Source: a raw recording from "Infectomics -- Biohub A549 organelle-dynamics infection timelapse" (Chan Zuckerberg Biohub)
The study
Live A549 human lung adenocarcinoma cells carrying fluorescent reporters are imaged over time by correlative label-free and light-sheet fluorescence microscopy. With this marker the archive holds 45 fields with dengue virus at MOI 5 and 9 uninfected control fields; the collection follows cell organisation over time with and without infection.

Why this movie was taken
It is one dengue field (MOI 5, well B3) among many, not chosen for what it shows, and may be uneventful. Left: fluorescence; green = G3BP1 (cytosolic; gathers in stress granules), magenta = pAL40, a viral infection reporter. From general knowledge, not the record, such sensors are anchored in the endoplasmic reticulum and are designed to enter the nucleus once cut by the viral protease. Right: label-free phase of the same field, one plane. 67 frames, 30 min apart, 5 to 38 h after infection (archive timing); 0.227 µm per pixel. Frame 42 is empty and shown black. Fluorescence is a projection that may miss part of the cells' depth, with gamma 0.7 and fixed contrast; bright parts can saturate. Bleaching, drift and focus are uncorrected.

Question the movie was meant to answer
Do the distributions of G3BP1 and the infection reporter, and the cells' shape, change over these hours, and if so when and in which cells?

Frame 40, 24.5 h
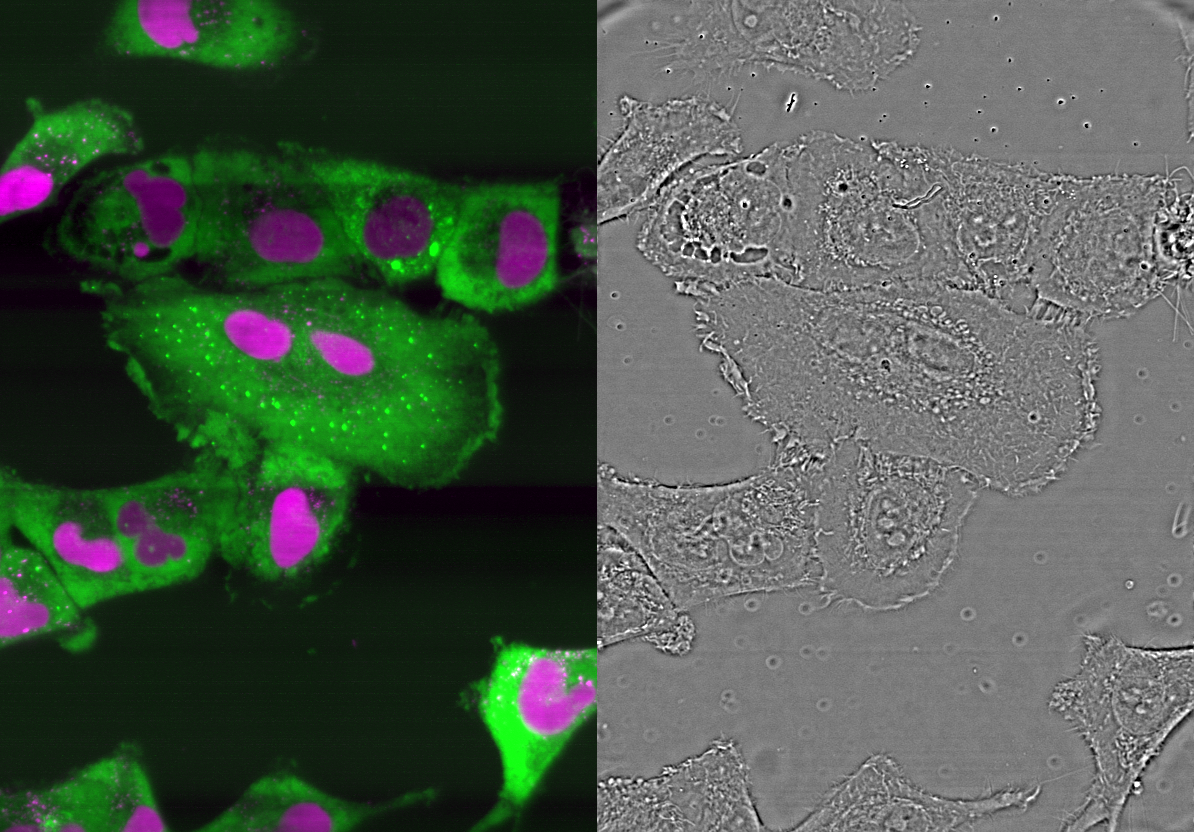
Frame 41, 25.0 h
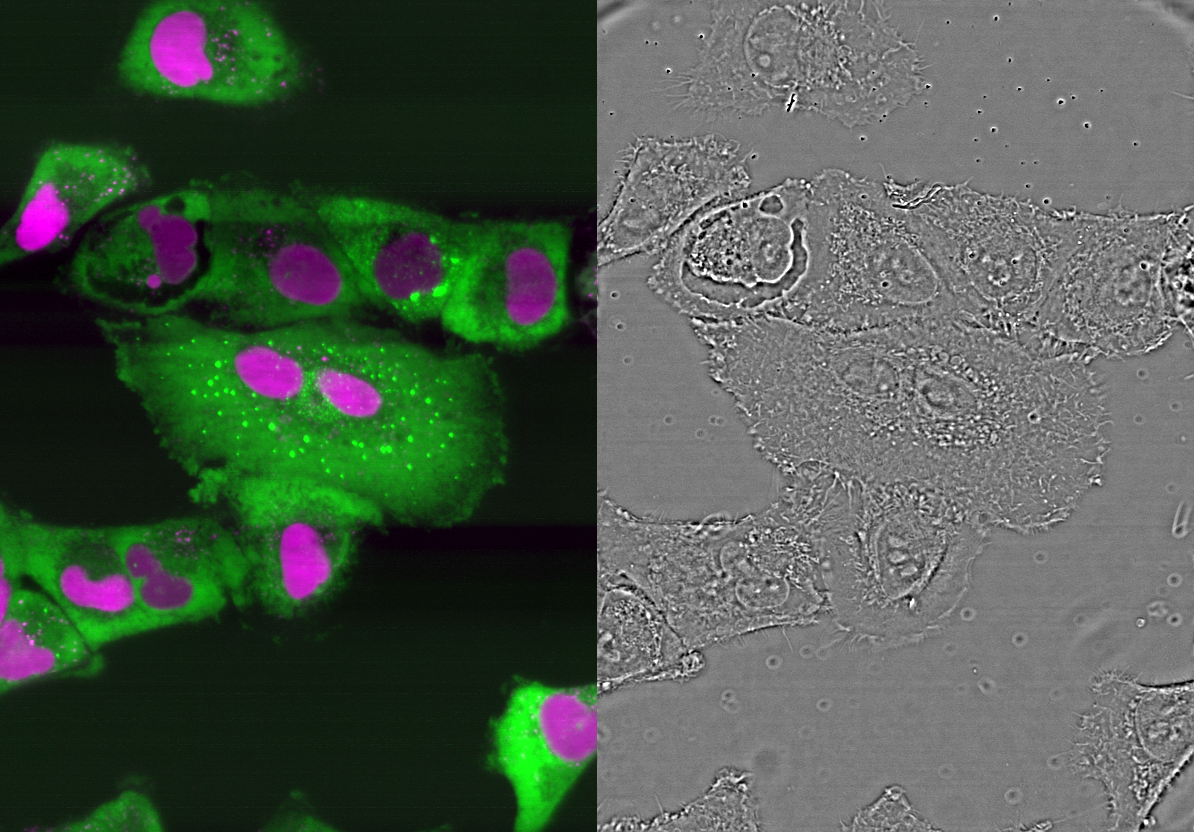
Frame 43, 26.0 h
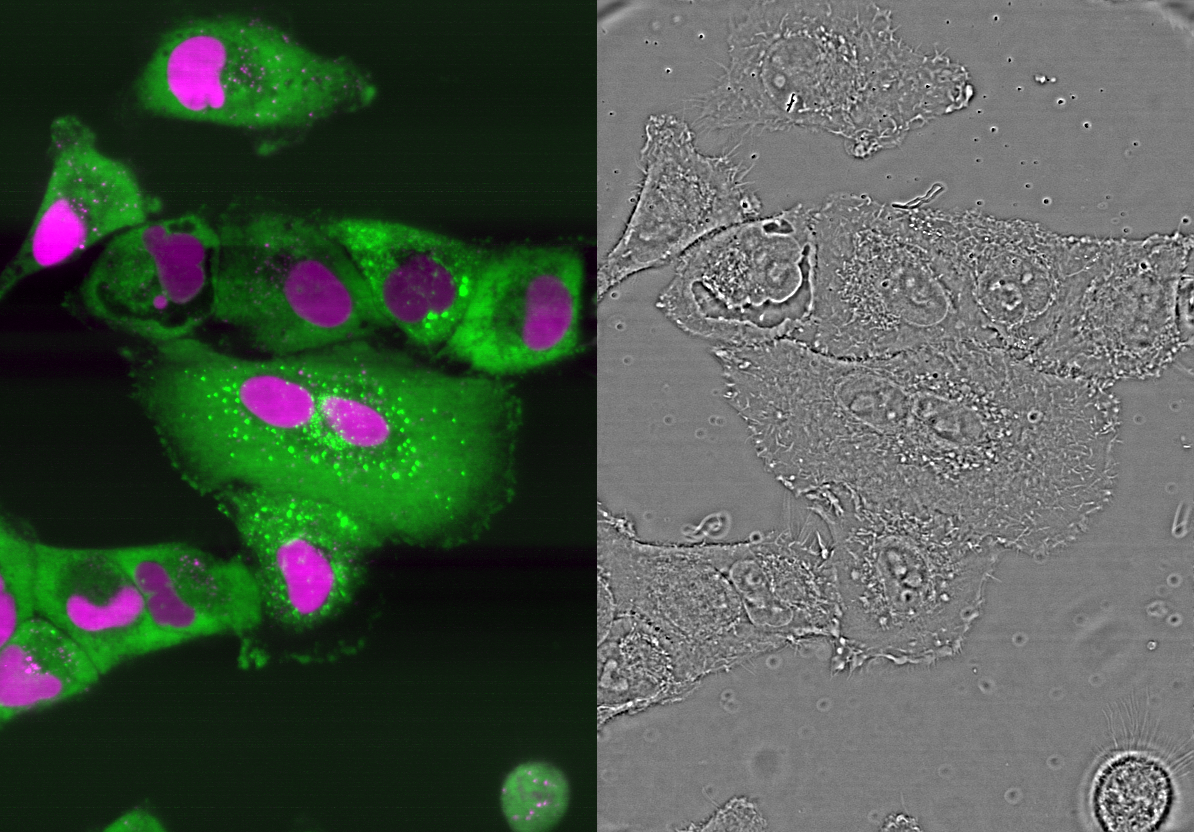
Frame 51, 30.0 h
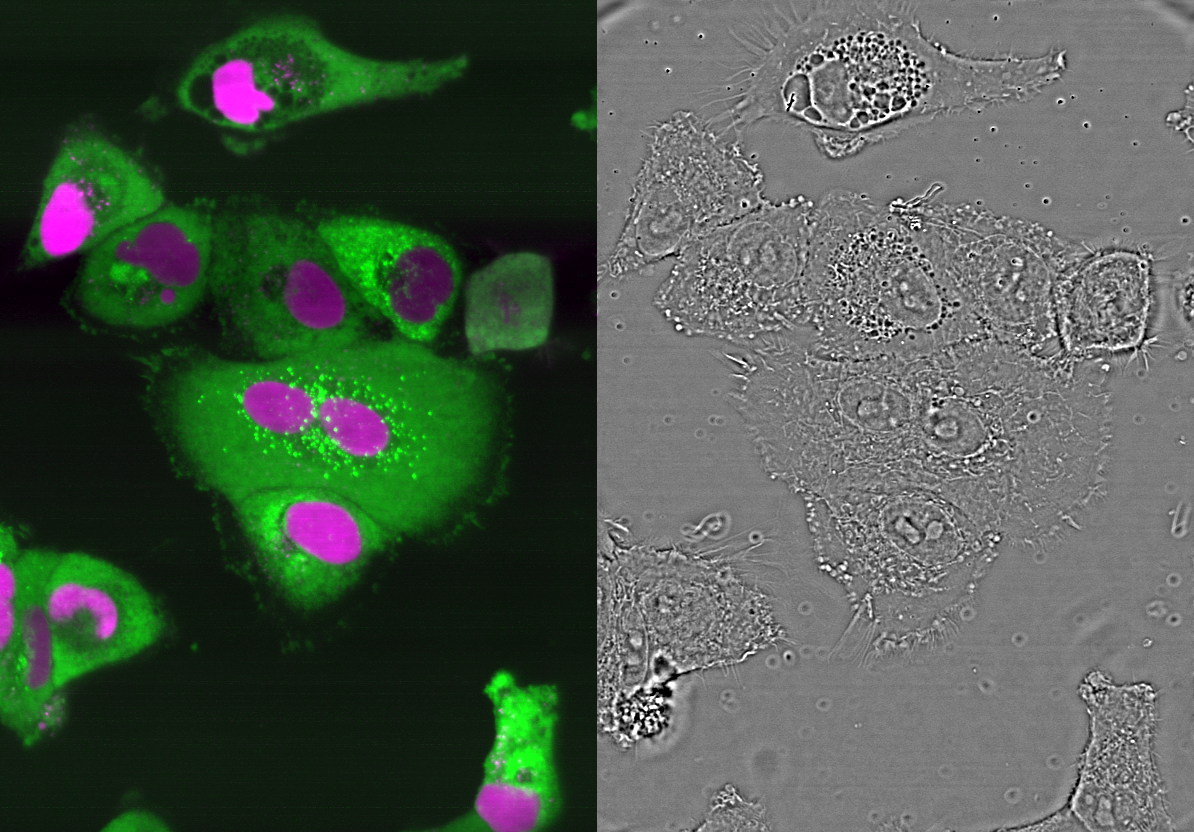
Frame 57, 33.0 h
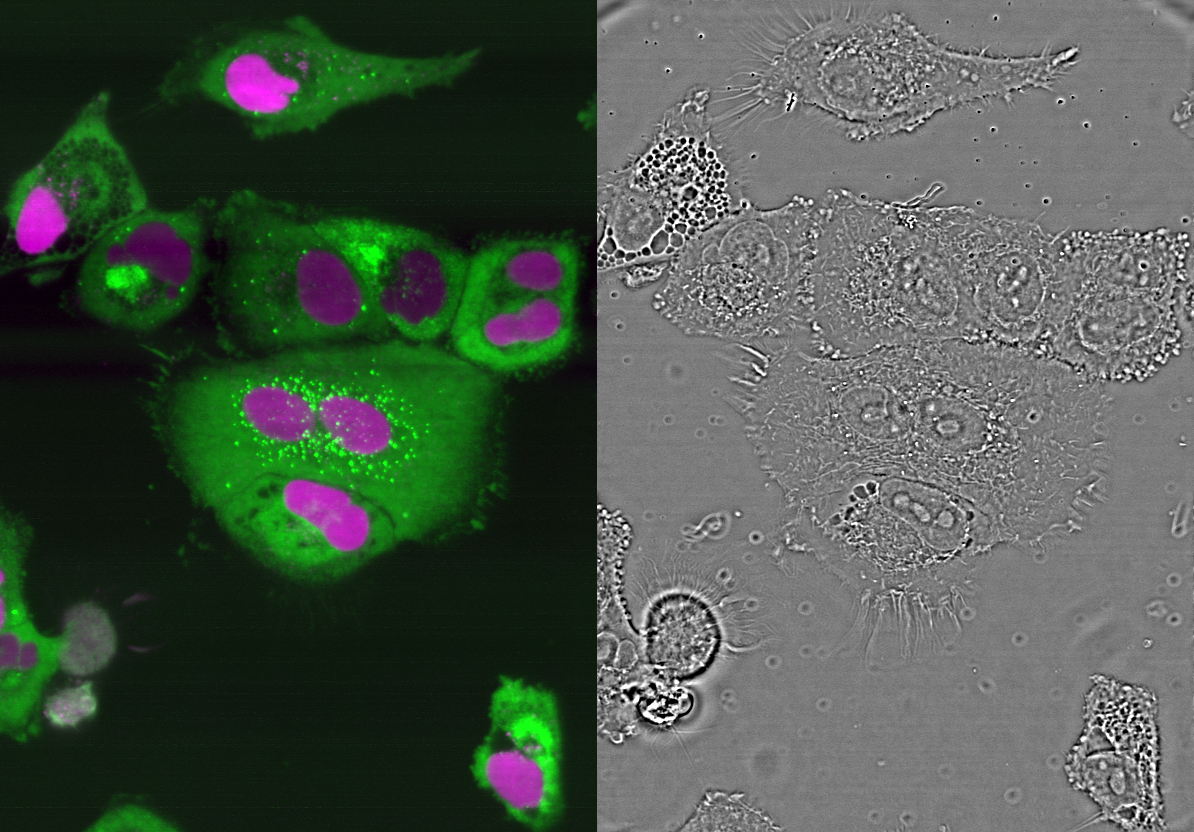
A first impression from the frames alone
Vacuole swelling and standing stress granules seem mutually exclusive within a cell. Seen: the two cells with long-lived G3BP1 granules (third cell from 17 h, binucleate cell from 24.5 h) never show the marked vacuolation. Cells that swell do so with G3BP1 largely dispersed, and several form granules only after clearing. The lower daughter dispersed its granules by 28.5 to 29.5 h, then vacuolated at 33 h and died. Inference: halting translation may limit the protein or membrane load that swells ER or endosomes, so granules could mark a protected state, and vacuole recovery could be the switch into it. The notes record vacuoles before granules but not the sparing of granule-bearing cells. Few cells, and the left-end cell's perinuclear patch is an ambiguous exception.

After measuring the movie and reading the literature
Vacuoles and G3BP1 granules usually separate, sometimes overlap
In 16 dengue-infected cells that filled with vacuoles, G3BP1 granules followed clearance in 8, overlapped with vacuoles in 3 and were not seen afterwards in 5, so the two states are often separate but do not exclude each other.

The decisive test, per-cell exclusion corrected for time of infection, was not run, and what could be counted by eye went against strict exclusion.

Late in this dengue infection several cells fill with large clear vacuoles, many of which later vanish, and several carry bright G3BP1 granules. The first reader proposed that the states exclude each other and that granules protect a cell.

In the main movie they are mostly apart. The central binucleate cell holds 21-55 spots at frames 44-66 with at most 1.2% vacuole area. Five of six vacuolated cells formed granules after clearing; the sixth died. Intermediate vacuole areas of about 3% coexist with 11-13 spots in three cells, and the lower-right cell kept a bright perinuclear G3BP1 arc while vacuolated, so the split is not clean.

Other wells weaken it. Of ten more vacuolated cells scored, three formed granules afterwards, three had both at once and four showed none in the frames viewed. The clearest overlaps are a B1 cell at frames 56-60 and a large A2 cell at 54-60. Overall, granules followed clearance in 8 of 16, overlapped in 3 and were not seen afterwards in 5.

Protection fares worse. Five of ten cells with earlier or standing granules later vacuolated, and one of the other five died soon after carrying granules. Neither lasting sparing nor survival is shown.

I therefore read these as two late states that are usually separate in time, can come in either order and can overlap. Vacuolated area peaks locally at frames 52-54 in four infected fields and not in the one control, so an infection clock could explain much of the separation; that measure also counts debris, which raises it further at the end. In B2 the whole-field granule signal fell after the vacuole wave, against a general switch.

The images could exaggerate separation: phase is one plane, fluorescence a projection that may miss depth, contrast is fixed, and I viewed selected frames and clear cells without blinding. They are less likely to create overlaps, because fluorescence alone shows holes and granules in the same cell.

Vacuole identity, translation, eIF2alpha signalling and cause are all untested. The nearest paper opened reports that dengue suppresses stress granules while repressing host translation (PMC5225315), so diffuse G3BP1 cannot be read as active host translation. In seven searches I found no report on vacuole timing relative to G3BP1 granules in dengue. What is left as new is that timing in a few cells, and it needs systematic scoring before it is worth much.

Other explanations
1. Granules mark a protected state (first reader). FOR: 5 granule-bearing cells never seen to vacuolate. AGAINST: 5 others with earlier granules did vacuolate, so 5 of 10; one of the 5 that did not (B2 large right) was dead at frame 54 after carrying granules at 45-52. Likelihood 0.1. A weaker form, that granules must disperse before most vacuolation, is open.
2. Shared clock: two independent states with their own preferred hours. FOR: dark phase area has a local peak at frames 52-54 in four infected fields (main 4.2, A2 5.2, B2 4.6, B1 5.4%), control 0.7-2.2%. AGAINST: the measure includes debris and rises higher again by frames 66-67 (5.2, 9.1, 6.4, 8.3%). Likelihood 0.45 as a contributor; not tested.
3. Cell size or flatness: long-lived granule cells are often large and flat, but the large A2 cell did vacuolate. Likelihood 0.2.
4. Detection. Phase is one plane and fluorescence a projection that may miss depth, so granules or vacuoles could be missed, making states look more separate. It cannot easily create the overlaps, where fluorescence alone shows both holes and granules in one cell. Likelihood 0.15 as a contributor.

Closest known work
Nearest opened: PMC5225315 (passages). Same: dengue, and A549 among its cells; stress granules as a readout. It reports that dengue and Zika suppress stress granules and eIF2alpha phosphorylation while repressing host translation. Different: no vacuole-granule comparison in the passages read. What is left as new is only the per-cell timing of reversible vacuoles against G3BP1 granules, in 16 cells.
PMC6613768 (opened, passages): Zika disrupts arsenite-induced stress granules; no vacuole passage found with the words searched.
PMC5342458 (opened, passages): review separating transient from irreversible vacuolization and listing viral agents under irreversible; many vacuoles here reverse.
PMC9555206 (abstract only): Zika-induced vacuoles as a paraptosis signature in neural progenitors.
PMC6385239 (abstract only): drug-induced ER and mitochondrial vacuolation blocked by cycloheximide, so the idea that less translation means fewer vacuoles is known for paraptosis.
PMC11581322 (abstract only): transient vacuolization with BK polyomavirus.
Stress-granule oscillation in hepatitis C is recalled only; a check did not return it.

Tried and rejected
Whole-field fractions cannot test exclusion because of debris and edges. Their spot fraction went against a general vacuole-to-granule switch: in B2 it fell from about 1.8% at frame 46 to about 1.0% at 56-60 after the vacuole wave; it rose in A2 and the main movie and only slightly in B1. The spot detector miscounts bridges between vacuoles. A table restricted to low phase contrast (sd<30) removes vacuolated cells by construction and was discarded. The time-stratified permutation test was not run, and A3 was not scored (call budget). ISR, translation and osmotic causes cannot be tested with these channels.

